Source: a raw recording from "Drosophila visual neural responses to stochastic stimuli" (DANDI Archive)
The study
The authors alter ion channel expression in single neuron types of the Drosophila motion-detection circuit and ask how the timing of excitatory and inhibitory inputs relates to speed tuning. Mi1 neurons are excitatory medulla inputs to T4, the direction-selective cells for light edges.

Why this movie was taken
It is one of many recordings collected to measure the visual responses of individual cell types; this one is a control with no manipulation listed (Mi1_GC6f, female). It was not picked for what it shows and may be uneventful. The single panel shows two-photon fluorescence (930 nm excitation) of Mi1 neurons in the optic lobe of a living fly, expressing GCaMP6f, which brightens as calcium rises. The session used visual stimuli, but what was shown during this clip, and when, is not stored. It is an excerpt (raw frames 3621-4400 of 11576), with 4 raw frames averaged into each movie frame: 195 frames over 59.69 s, about 0.31 s apart, assuming the stated 13 Hz (the series header says 3 Hz, taken to be an error). Averaging hides faster changes. Stored frames appear already motion-corrected, so jumps or black margins may remain; bleaching is uncorrected. Smoothed by 1 px, fixed contrast, enlarged 2x; possibly rotated or mirrored. Horizontal stripes or uniform flicker are probably stray stimulus light. Scale not recorded.

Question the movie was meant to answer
Does calcium in control Mi1 neurons change during a visual-stimulus session, and if so where and with what time course?

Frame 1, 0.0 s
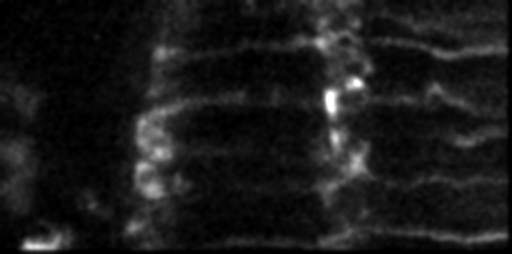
Mi1 neurons are columnar cells, roughly one per visual column, that carry brightness increments across the medulla. From other work, light reduces glutamate release from the lamina neuron L1, relieving Mi1 of inhibition; Mi1 then depolarizes and, in layer 10, releases acetylcholine onto T4 dendrites. T4 compares this input with differently timed excitatory and inhibitory inputs to extract direction, so the kinetics of Mi1 matter for speed tuning. The recording asks when calcium rises and falls in unmanipulated Mi1 cells while stimuli are shown, with stimulus timing unknown here.

Several neighbouring Mi1 neurites run in parallel, as expected of cells in adjacent columns, and they spread into knotted arbors at two levels. The neurites continue out of view beyond one arbor band but mostly end at the other, so the terminal band is probably layers 9–10, the middle one layer 5, with layer 1 outside the field; the opposite orientation is not excluded.

At this moment GCaMP6f is brightest in a few layer-5-like varicosities, while the terminals, enlarged in the close-up, are moderately bright and the connecting neurites dim. That pattern could reflect local calcium, but also the amount of indicator, neurite thickness and focus. One frame therefore cannot separate resting from active cells; later changes within the same arbors will.

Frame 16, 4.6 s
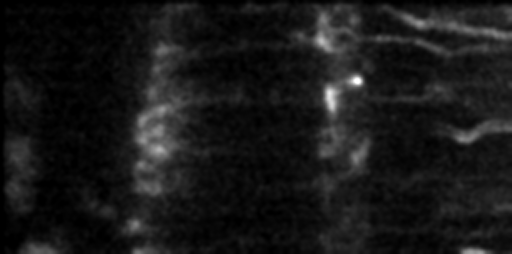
The brain most likely shifted in depth here, carrying different parts of the Mi1 array through the optical plane, while faint bands of probable stray stimulus light appear at about 2.3 s. Two neurites at one edge of the array fade, one early and the other, by about half, after 2.5 s; neurites at the opposite edge and near the middle become sharper by 4.6 s. A fall in calcium would dim a cell within a constant outline, but here the paired rings of the terminals loosen and one layer-5-like varicosity breaks up. In other fly recordings, muscle contractions and body movements displace the brain this way. The timing also allows a stimulus-linked change in the edge column.

The columns do not change alike. The hooked terminal ends as bright as it began, whereas the neighbouring terminal and the layer-5-like arbor beside the varicosities end about 30% dimmer, so a modest calcium fall could be hidden in that column. Two layer-5-like varicosities stay brightest throughout although they weaken slightly, which suggests abundant indicator or sustained local calcium. The brief dimming at 1.5 s reverses by 2.5 s and is not clearly a response.

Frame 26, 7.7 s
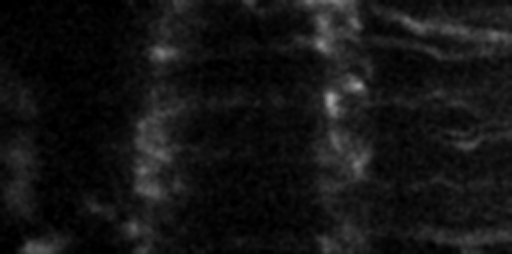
Most of the Mi1 array dims in two steps, but movement again accounts for the clearest changes. Between 5.5 and 6.8 s, the terminals and the two brightest layer-5-like varicosities lose signal while largely keeping their outlines. A small fall in calcium could do this, for example if L1 inhibition resumed, but the outermost neurites blur at the same time, so loss of focus is at least as likely.

The signal partly recovers at 7.1 s. By 7.7 s, the hooked terminal and its incoming neurite fade, and a thick distal neurite is replaced by faint paired strands, perhaps because the brain moved during the averaging. Meanwhile a neurite at one edge of the array and a layer-5-like arbor at the other gain signal. Such mixed gains and losses fit a different optical plane better than one shared response. The bright varicosities also weaken and change shape, so their earlier steadiness partly reflected good focus.

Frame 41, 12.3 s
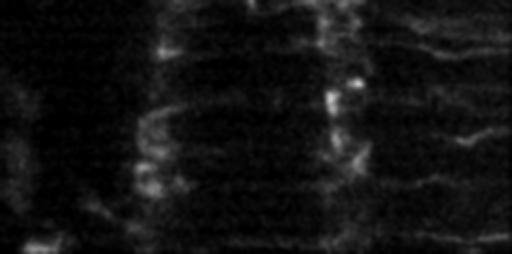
The Mi1 array comes back into focus by 8.6 s, after the bands of probable stray stimulus light end near 7.3 s, then keeps wavering. The terminals and the brightest layer-5-like varicosities brighten together, as in a shared response. However, the hooked terminal regains its incoming neurite, the paired distal strands merge back into one thick process, and a neurite at one edge of the array blurs and dims. Calcium alone would not redraw cells this way.

The clearest slower change is in the column at the other edge. Its distal neurite, which faded while the bands were present, regains its starting brightness by 8.6 s, and its small terminal nearly doubles by 9.5 s. A stimulus-linked calcium rise or a returning tilt could do this; the structure beyond the terminal band rises with them and favours some tilt. By 12.3 s that terminal and that structure have dimmed again while the main terminals stay sharp.

The middle distal neurite fades by 9.8 s, returns partly doubled at 10.8 s and is single again by 11.7 s, so its brightness follows its outline. At 10.8 s a thin bridge joins the two brightest varicosities; they may be branches of one Mi1 arbor, although overlap between neighbouring cells could look similar.

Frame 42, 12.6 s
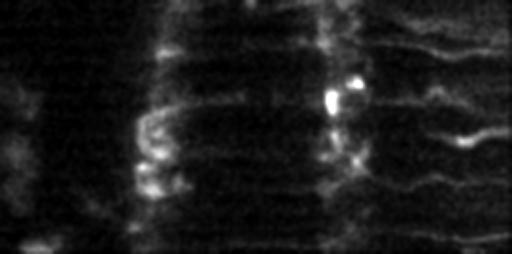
The Mi1 array brightens together within about 0.3 s, just as bands of probable stray stimulus light return near 12.3 s, making this the best candidate so far for a visual calcium rise, though focus also improves. The hooked terminal more than doubles and the neighbouring terminal nearly does, along with the neurite entering the hook, the two brightest layer-5-like varicosities and a thick distal neurite. A light increment could do this by relieving Mi1 of L1's inhibition, so that depolarization opens calcium channels along the cell, and GCaMP6f is fast enough to report it.

Against a pure response, a bright spot resolves inside the hooked terminal, a nearby layer-5-like arbor changes from a V to an X shape, and other neurites sharpen, as expected if the plane shifted. A distal neurite at one edge also gains about as much as the central terminals, so the change is not confined to a few cells. A full-field stimulus could cause that as well as refocusing. The column at the other edge gains little. A decay within unchanged outlines would favour calcium.

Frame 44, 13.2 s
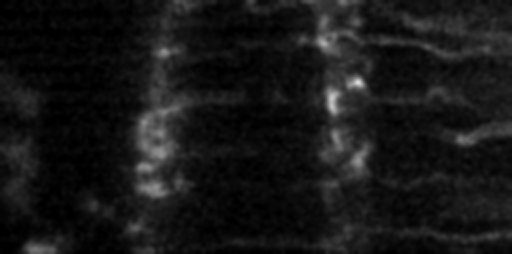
The Mi1 array loses much of the signal it gained at 12.6 s, which allows a brief calcium rise but does not establish one. At 12.9 s movement is a confound, because the distal neurites blur and one of the two brightest layer-5-like varicosities splits in two. By 13.2 s that varicosity is single again and the hooked terminal's curve and incoming neurite are redrawn, while both terminals, both varicosities and the thick distal neurite are about a third dimmer. The hook, however, is less crisp than at its peak, so defocus has not fully reversed and can account for part of the loss. A fall over about 0.6 s would suit GCaMP6f as calcium is pumped out after the first transient of an ON response; the bands of probable stimulus light are still present, so light switching off is not the reason.

The return of focus is also incomplete elsewhere: the X-shaped arbor loses an arm, and near one edge of the array a layer-5-like arbor shows a new loop. That could be a neighbouring column responding later, but the new loop makes a changed plane more likely.

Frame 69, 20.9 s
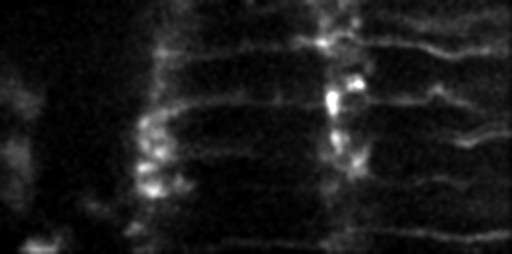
The central Mi1 cells first dim and then become brighter than at the start, one column ahead of its neighbour, probably through a change of depth followed by a calcium rise. From 13.2 to 15.7 s both terminals and the layer-5-like varicosities weaken, but the distal neurites of other columns also fade and the thick neurite sharpens, so much of this loss is probably defocus.

The terminal next to the hook and the layer-5-like arbor beside the varicosities recover first: both are rising by 17.8 s and that terminal has doubled by 18.2 s, when the hook has gained less than half. The hook and the two brightest varicosities follow, mainly between 18.5 and 19.7 s, within similar outlines and while the edge neurites gain only modestly. This staggered, cell-by-cell order suits depolarization of separate columns better than general refocusing. The bands of probable stimulus light ended near 17.2 s, so the rise is not a simple response to that light; input from elsewhere, relief from surround inhibition or spontaneous activity could drive it. These sites are still bright at 20.9 s, so this elevation outlasts the 12.6 s candidate. The thick distal neurite doubles, merges and thins again, so movement still contributes.

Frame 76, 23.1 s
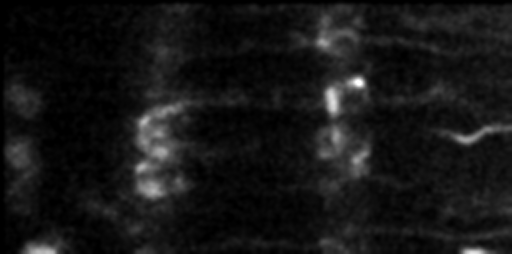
The brain slides to a new depth just as bands of probable stray stimulus light return near 22.3 s, and the calcium elevation in the central Mi1 cells may be decaying underneath. The array wavers until 22.2 s without a clear loss. After that the distal neurites of edge columns fade, and the small edge terminal halves by 22.8 s. Meanwhile the thick distal neurite merges from two strands into one sharp process, and a bright structure that entered at the distal field border from 22.2 s remains. Opposite changes like these point to a different optical plane, as does the black margin left by motion correction. Because the shift accompanies the return of the light, the stimulus may have made the fly move.

Both terminals and the two brightest layer-5-like varicosities also dim by roughly a fifth over the last second, the varicosities largely within their outlines and the hook of one terminal still crisp. That leaves room for a modest fall in calcium. The neighbouring layer-5-like arbor, however, loosens from a compact spot into a fainter, ring-like shape, so its loss is at least partly focus.

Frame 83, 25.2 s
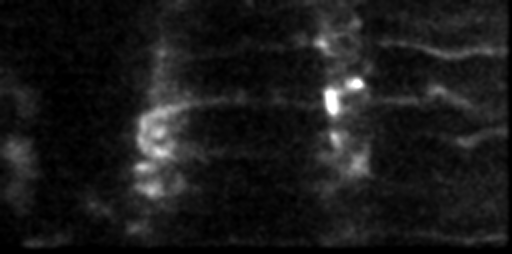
The central Mi1 cells fade until about 23.7–24.0 s and then recover; the cell ending in the hook probably begins a calcium rise while the brain is still returning to its earlier depth and the bands of probable stimulus light are present. The fading is mostly defocus, because the terminals blur and the thick distal neurite splits into two strands. That weakens the idea that calcium was slowly decaying before.

At 24.6 s the two brightest layer-5-like varicosities and the hooked terminal have all brightened by roughly a quarter to a half, while the neighbouring terminal has barely changed and the distal neurites remain faint. By 25.2 s the hook and the larger varicosity are about twice as bright as at 23.7 s, against about a third for the neighbour. This gain, shared by terminal and layer 5 but stronger in one column, fits depolarization of a whole Mi1 cell better than general refocusing, though a tilted plane could mimic it. The hook still sharpens and its inner spot reappears as edge-column distal neurites return, so focus adds to the rise.

The thick distal neurite meanwhile dims and the bright structures at the field border leave, confirming a depth or sideways shift. How long the varicosities stay bright should help separate calcium from focus.

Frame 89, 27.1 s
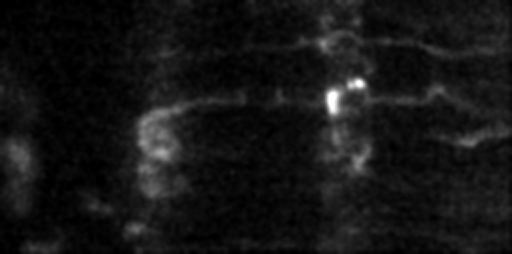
The central Mi1 cells hold their layer-5-like signal for about 2 s, then the terminals fade, probably as calcium falls while the brain shifts slightly. The two brightest varicosities stay near the display limit until 26.5 s and shrink only a little by 27.1 s, so this elevation outlasts the 12.6 s candidate, although saturation could hide a decline. Both terminals waver until 26.5 s, then dim over about 0.6 s while the neurite entering the hooked terminal stays sharp. That favours waning depolarization, but the hook's inner spot and the neighbouring terminal's outline also dissolve, so defocus contributes.

Movement is clear elsewhere: a faint neurite beside the X-shaped arbor appears only around 25.8 s, the thick distal neurite lengthens and partly doubles, and one edge neurite nearly vanishes. At the opposite edge, a neurite now runs almost continuously past its layer-5-like loop. The two bright varicosities sit on a ring beside the central neurite, supporting the earlier suggestion that they belong to one Mi1 arbor.

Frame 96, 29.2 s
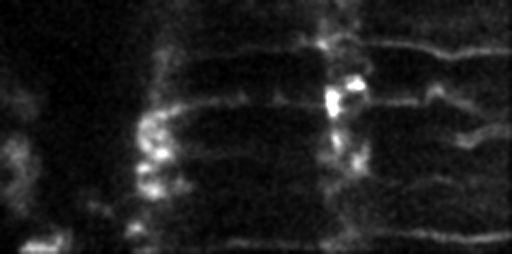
The central Mi1 cells lose signal until about 28.3 s, after the bands of probable stimulus light end near 27.2 s, and then the whole array brightens by 29.2 s. In the cell ending in the hook, the terminal falls by about a third and the two brightest layer-5-like varicosities dim within stable outlines, as expected if Mi1 repolarizes when light stops; the terminal beside the hook barely changes. The central distal neurite nearly vanishes and the terminals soften by 28.3 s, so defocus also contributes.

The later brightening is less selective. By 28.6 s the terminals' rings are already resolved, and both terminals and the varicosities gain most of their brightness over the next 0.6 s, but edge-column neurites, a small edge terminal and a bright structure beyond the terminals strengthen too. A calcium rise shared by many columns is possible, yet the probable stimulus light is absent, so it is not a simple response to that light, and refocusing explains the breadth. Terminals and layer 5 rise together here. One edge neurite reappears by 27.7 s, before this rise, so its return reflects movement or a separate change in that column.

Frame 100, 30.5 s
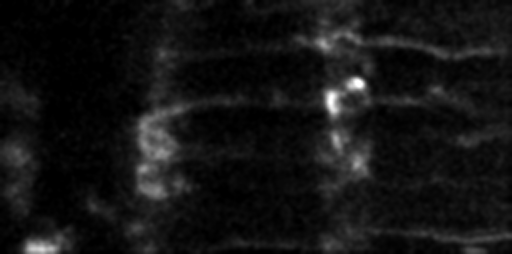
The Mi1 array dims again after 29.2 s, and falling calcium is possible in the central cells, but much of the loss is shared by all columns. In the first 0.3 s both terminals drop by about a fifth, and so do the distal neurites of both edge columns, which points to a small focus change. The later loss is more mixed: one edge neurite recovers briefly at 29.8 s while the terminals continue to fade, and the hook, its incoming neurite and the neighbouring ring remain recognizable at 30.5 s. Waning depolarization, with calcium being pumped out, would explain this slower part.

The two brightest layer-5-like varicosities stay near the display limit until 30.2 s and shrink only by 30.5 s. Terminals also faded first near 27 s; calcium might clear faster there, but saturation could hide an equally early layer-5 decline.

Focus still contributes at the end: the thick distal neurite dims, partly doubles and fades again, while the small terminal near the other edge nearly disappears by 30.5 s.

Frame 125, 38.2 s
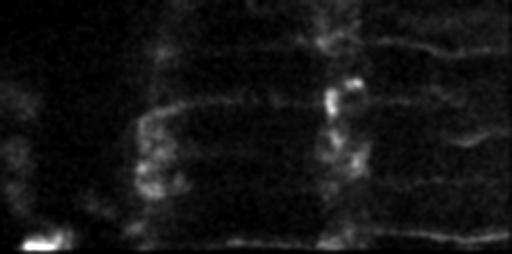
The Mi1 array passes to another depth and back, and the column at one edge strengthens, while the cell ending in the hook finishes dimmer. By 32.9 s, soon after bands of probable stimulus light return near 32.2 s, the thick distal neurite becomes one sharp, bright process while edge-column neurites fade and a bright structure enters at the distal border, the same combination seen near 23 s. The two brightest varicosities nevertheless stay near the display limit, so either their calcium remains raised or they still lie in focus.

They then weaken to a minimum near 35.7 s, but the terminals blur and the distal neurites pale too, so much of that loss is defocus. From about 35 s one edge column's neurite doubles, and the structure beyond the terminals becomes the brightest object in view by 37.8 s. This starts before the light bands end near 37.2 s and the structure may not belong to Mi1, so tilt is likelier than a visual response.

By 38.2 s the hook and its incoming neurite are clear again, yet the hook and both varicosities remain below their 30.5 s level within similar outlines, while the neighbouring terminal has regained its own. That difference favours lower calcium in the hook's cell, although the opposite edge neurite is also dimmer.

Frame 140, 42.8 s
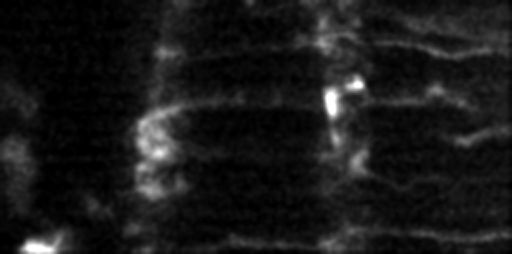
One central Mi1 cell probably undergoes a new calcium rise at the end of this interval, as bands of probable stimulus light return near 42.2 s, after several seconds in which small movements made the array waver without a lasting response. Between 41.8 and 42.8 s the hooked terminal and the two brightest layer-5-like varicosities brighten by about half to four-fifths within similar outlines, with the hook's incoming neurite, and the distal neurite in line with them strengthens too. The neighbouring terminal gains less, and the neurite of one edge column hardly changes. Gain along one continuous path, timed to the light, fits an ON response: L1 releases less glutamate, the whole columnar cell depolarizes and calcium enters. It also supports the idea that the two varicosities belong to the Mi1 cell ending in the hook.

Focus still contributes: the distal neurite's swelling had already appeared faintly at 39.7 and 41.8 s, the opposite edge neurite strengthens somewhat, and a small terminal spot in an edge column also sharpens. Meanwhile the layer-5-like arbor beside the varicosities narrows to a strand, and the thick distal neurite broadens until 41.2 s, then weakens. Whether the hook dims again with its shape intact will test the calcium reading.

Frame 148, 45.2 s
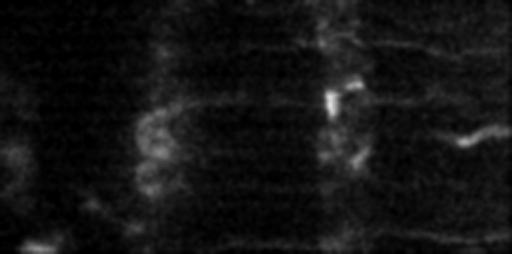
The Mi1 cell ending in the hook peaks near 43.1 s and then probably loses calcium, which largely meets the test set in the last note. Between 42.8 and 43.1 s the hook still gains while the neighbouring terminal already fades, so these two adjacent cells are not following one focus change. From 43.1 to 43.7 s the hook loses about a quarter, and its inner spot and incoming neurite dim with their shapes intact, while one edge column's neurite stays sharp and is traced further toward its terminal. The two brightest layer-5-like varicosities shrink more slowly within similar outlines. The bands of probable stimulus light persist, so this looks like the sag after an ON peak; in other work Mi1 calcium also jumps at light onset and settles to a plateau (PMC13211874).

The later loss is less specific. By 45.2 s both edge-column neurites and the bright structure beyond the terminals have paled too, while the thick distal neurite, split in two at 43.1 s, becomes one sharp, brighter process, as in earlier depth shifts. The neighbouring terminal partly returns at 44.3 s, probably through focus. The hook's decay therefore looks real at first, but its full size and duration cannot be read.

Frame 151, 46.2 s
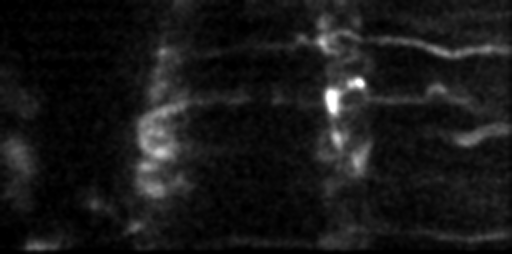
The central Mi1 cells probably begin another calcium rise as the brain returns from the depth shift noted at 45.2 s, but refocusing accounts for much of the gain. The terminals and distal neurites first pale together at 45.5 s. By 45.8 s the two brightest layer-5-like varicosities are brightening within similar outlines and one edge neurite is sharpening, while the thick distal neurite nearly vanishes, so the plane is still moving.

Most of the gain comes in the next 0.3 s. The hook is already recognizable at 45.8 s, yet it, its incoming neurite and the neighbouring terminal brighten further, as renewed depolarization would cause. However, the distal neurite's swelling and a compact layer-5-like spot resolve together, and the sharpening edge neurite gains strongly too, making this less selective than the 42.8 s rise. A wider ON response is possible, but the opposite edge neurite changes little, so tilt could also explain the pattern. The ring joining the bright varicosities is clearer, further supporting a single arbor.

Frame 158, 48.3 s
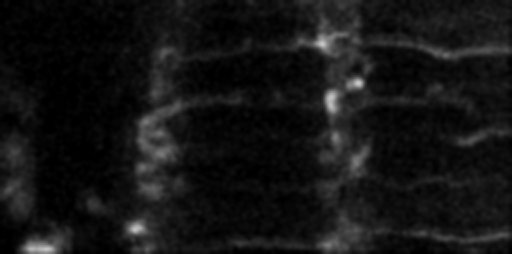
The cell ending in the hook probably loses calcium around the time the bands of probable stimulus light end near 47.2 s, while a column at one edge of the array brightens. The two brightest layer-5-like varicosities shrink from 46.8 s within similar outlines, and both terminals dim until 47.7 s. The terminals blur on the way, so defocus contributes, but by 48.3 s the hook and its incoming neurite are crisp again and the hook is more than 40% dimmer than at the start. Waning Mi1 depolarization after light stops explains that better than focus alone. The partial rebound at 48.0 s is shared by edge neurites and is mostly gone by 48.3 s, so it is not a clear response.

The small edge terminal more than doubles between 47.1 and 48.0 s, as the light ends, and the structure beyond it follows. The same column also recovered after the light stopped near 7 s. Mi1 cells viewing a region beside the stimulus could rise when surround inhibition lifts. However, a faint neurite nearby reappears from 47.7 s and the edge column's own neurite becomes traceable further, so stimulus-linked movement could give the same picture.

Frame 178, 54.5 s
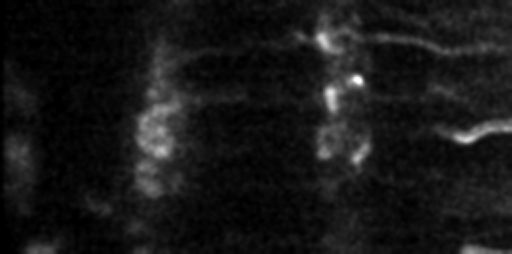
The Mi1 array brightens twice; the first rise is probably mostly focus, and the second is a better calcium candidate although the brain lies at another depth. After dimming together by 49.2 s, both terminals, the two brightest layer-5-like varicosities and a small edge terminal brighten between 50.5 and 51.4 s, mostly within the last 0.3 s, then fade by 52.3 s. The hook and its incoming neurite keep their shape through that fall. The thick distal neurite, however, rises and falls with them and proportionally at least as much, which a brief return of focus would explain.

Bands of probable stimulus light return near 52.2 s. By 53.5 s the thick neurite is bright again while the terminals blur and the column at the other edge fades, so the plane has moved. By 54.5 s the hook, the two varicosities and an edge column's layer-5-like arbor brighten by roughly half, the neighbouring terminal less. The ring-shaped arbor beside the varicosities keeps its outline from 53.5 s, and the thick neurite gains little beyond its 53.2–53.5 s level, favouring renewed depolarization in several columns. The rise comes about 2 s after the light, too late for a simple onset response, and the sharper hook leaves a share to focus.

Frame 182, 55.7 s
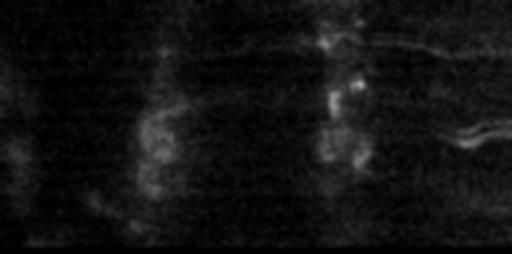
The central Mi1 cells dim again after the rise at 54.5 s, but movement explains this loss as well as falling calcium does. At 54.8 s the hooked terminal and the two brightest layer-5-like varicosities are still bright, and the hook's incoming neurite sharpens into a nearly continuous process. Over the next 0.3 s the hook and both varicosities lose about a quarter to a third of their signal within similar outlines, and the ring-shaped arbor beside them stays recognizable. Waning depolarization, with calcium being pumped out, would do this, but the thick distal neurite, which had gained little during the rise, falls by a similar third, so a shared loss of focus is likely.

The edge column's layer-5-like arbor dims earlier, by 54.8 s, but it turns from a compact spot into a looser loop, so a changed plane is as likely as an earlier calcium decay there.

By 55.7 s the thick neurite and the edge neurite both double while the ring-shaped arbor blurs. That suggests the brain moved during averaging, so this last loss says little about calcium.

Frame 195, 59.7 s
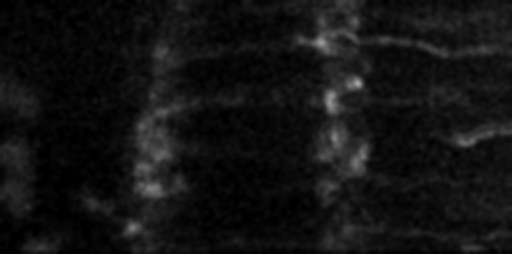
The Mi1 array returns to focus, and a brief calcium rise may follow in several neighbouring columns about 1 s after the bands of probable stimulus light end near 57.2 s. The terminals are soft until 56.9 s, while a thin neurite can be traced from the hook to the ring bearing the two brightest varicosities, strengthening the view that they belong to one Mi1 cell. By 57.8 s the terminals' rings have resolved, yet the hook, the neighbouring terminal and the small edge terminal brighten further by 58.5 s, the neighbour and edge more than the hook. Distal neurites of columns on that edge sharpen at the same time, so focus contributes. From 58.5 to 59.7 s both main terminals dim with their rings still recognizable while the opposite edge neurite nearly holds; falling calcium or tilt could explain it.

Over the minute, the light bands alternate about 5 s on and 5 s off, a likely stimulus cycle. One edge column dims at every onset and usually recovers in the dark phase, whereas the cell ending in the hook, compared with its neighbours, tends to be brighter during light and declines at its end. Brain shifts follow the same cycle, so calcium changes in control Mi1 cells are probable, and visual responses likely but not cleanly separated from movement.

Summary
Mi1 neurons carry brightness increments across the medulla. From other work, light reduces L1's glutamate release, relieving Mi1 of inhibition; Mi1 depolarizes, calcium enters and its layer-10 terminals excite T4. Here several parallel columnar cells show terminals (probably layers 9–10) and layer-5-like arbors.

Faint bands of probable stray stimulus light come and go every 10 s, on for about 5 s from 2.3, 12.3, 22.3, 32.2, 42.2 and 52.2 s. Five-second light and dark flashes are a standard test of Mi1 (PMC13211874), so this is probably the stimulus cycle, though the bands do not prove which half was brighter.

The hook, its two bright layer-5-like varicosities and the middle neurite vary as one cell. The neighbouring terminal and the arbor beside the varicosities vary as another. The hook's cell probably had calcium rises near 25 and 43 s, within light phases, and the neighbour led a longer elevation from about 18 to 22 s, in a dark phase. Candidates near 12.6, 29.2, 46.2, 51.4, 54.5 and 58.5 s are less secure because most columns, or a neurite marking focus, changed together.

Brain movement repeatedly changed the optical plane, notably near 4.6, 15, 23, 33, 45 and 53 s. Distal neurites then appeared, doubled or vanished, which calcium alone would not do. The dimmer array at 59.7 s may reflect focus, bleaching or lower calcium.

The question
Partly answered. Calcium probably changes in control Mi1 cells, and part of the change is probably visual. The best single event follows light onset near 42.2 s: the hook's cell rises from 41.8 to 43.1 s and falls by 43.7 s, while the neighbouring terminal, already fading by 43.1 s, parts company with it. Compared with its neighbours, that cell was brighter in light phases and declined at all six light ends, but by itself it did not follow the cycle reliably. One edge column's neurite did the opposite, dimming at all six light onsets and averaging about 40% less signal in light, without becoming much wider. Rises took roughly 0.3–1 s and terminal decays about 0.5–2 s, limited by frame averaging and GCaMP6f. Movement follows the same cycle, so amplitudes are unreliable.

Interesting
1. Adjacent cells could be told apart: signals within each proposed cell rose and fell together far more closely than the two terminals lying side by side. Confidence is moderate to high for cell identity. Fast wavering shared by all columns is probably mostly movement. Single-cell labelling would test it.

2. Columns differed in sign relative to the light. In another recording from this fly, most arbors dimmed during the bands with unchanged shape, while in another control fly arbors brightened strongly, although the bands there were faint. Edge columns may look beside the screen and be held down by surround inhibition. Published Mi1 analyses kept only sites positively correlated with the flash (PMC6845231), so sites of opposite sign may be set aside. Confidence is low to moderate, since tilt or uncertain light polarity could mimic it. Mapping receptive fields with a second, calcium-insensitive marker would test it.

3. Similar displaced views recurred, and most of the larger sideways shifts came within 3 s of light onset, so the stimulus may make the fly move. In other work on flies, octopamine alters motion-pathway responses (PMC3411070), so some calcium changes might also be state-linked; filming behaviour during imaging, with and without octopamine block, would test this.

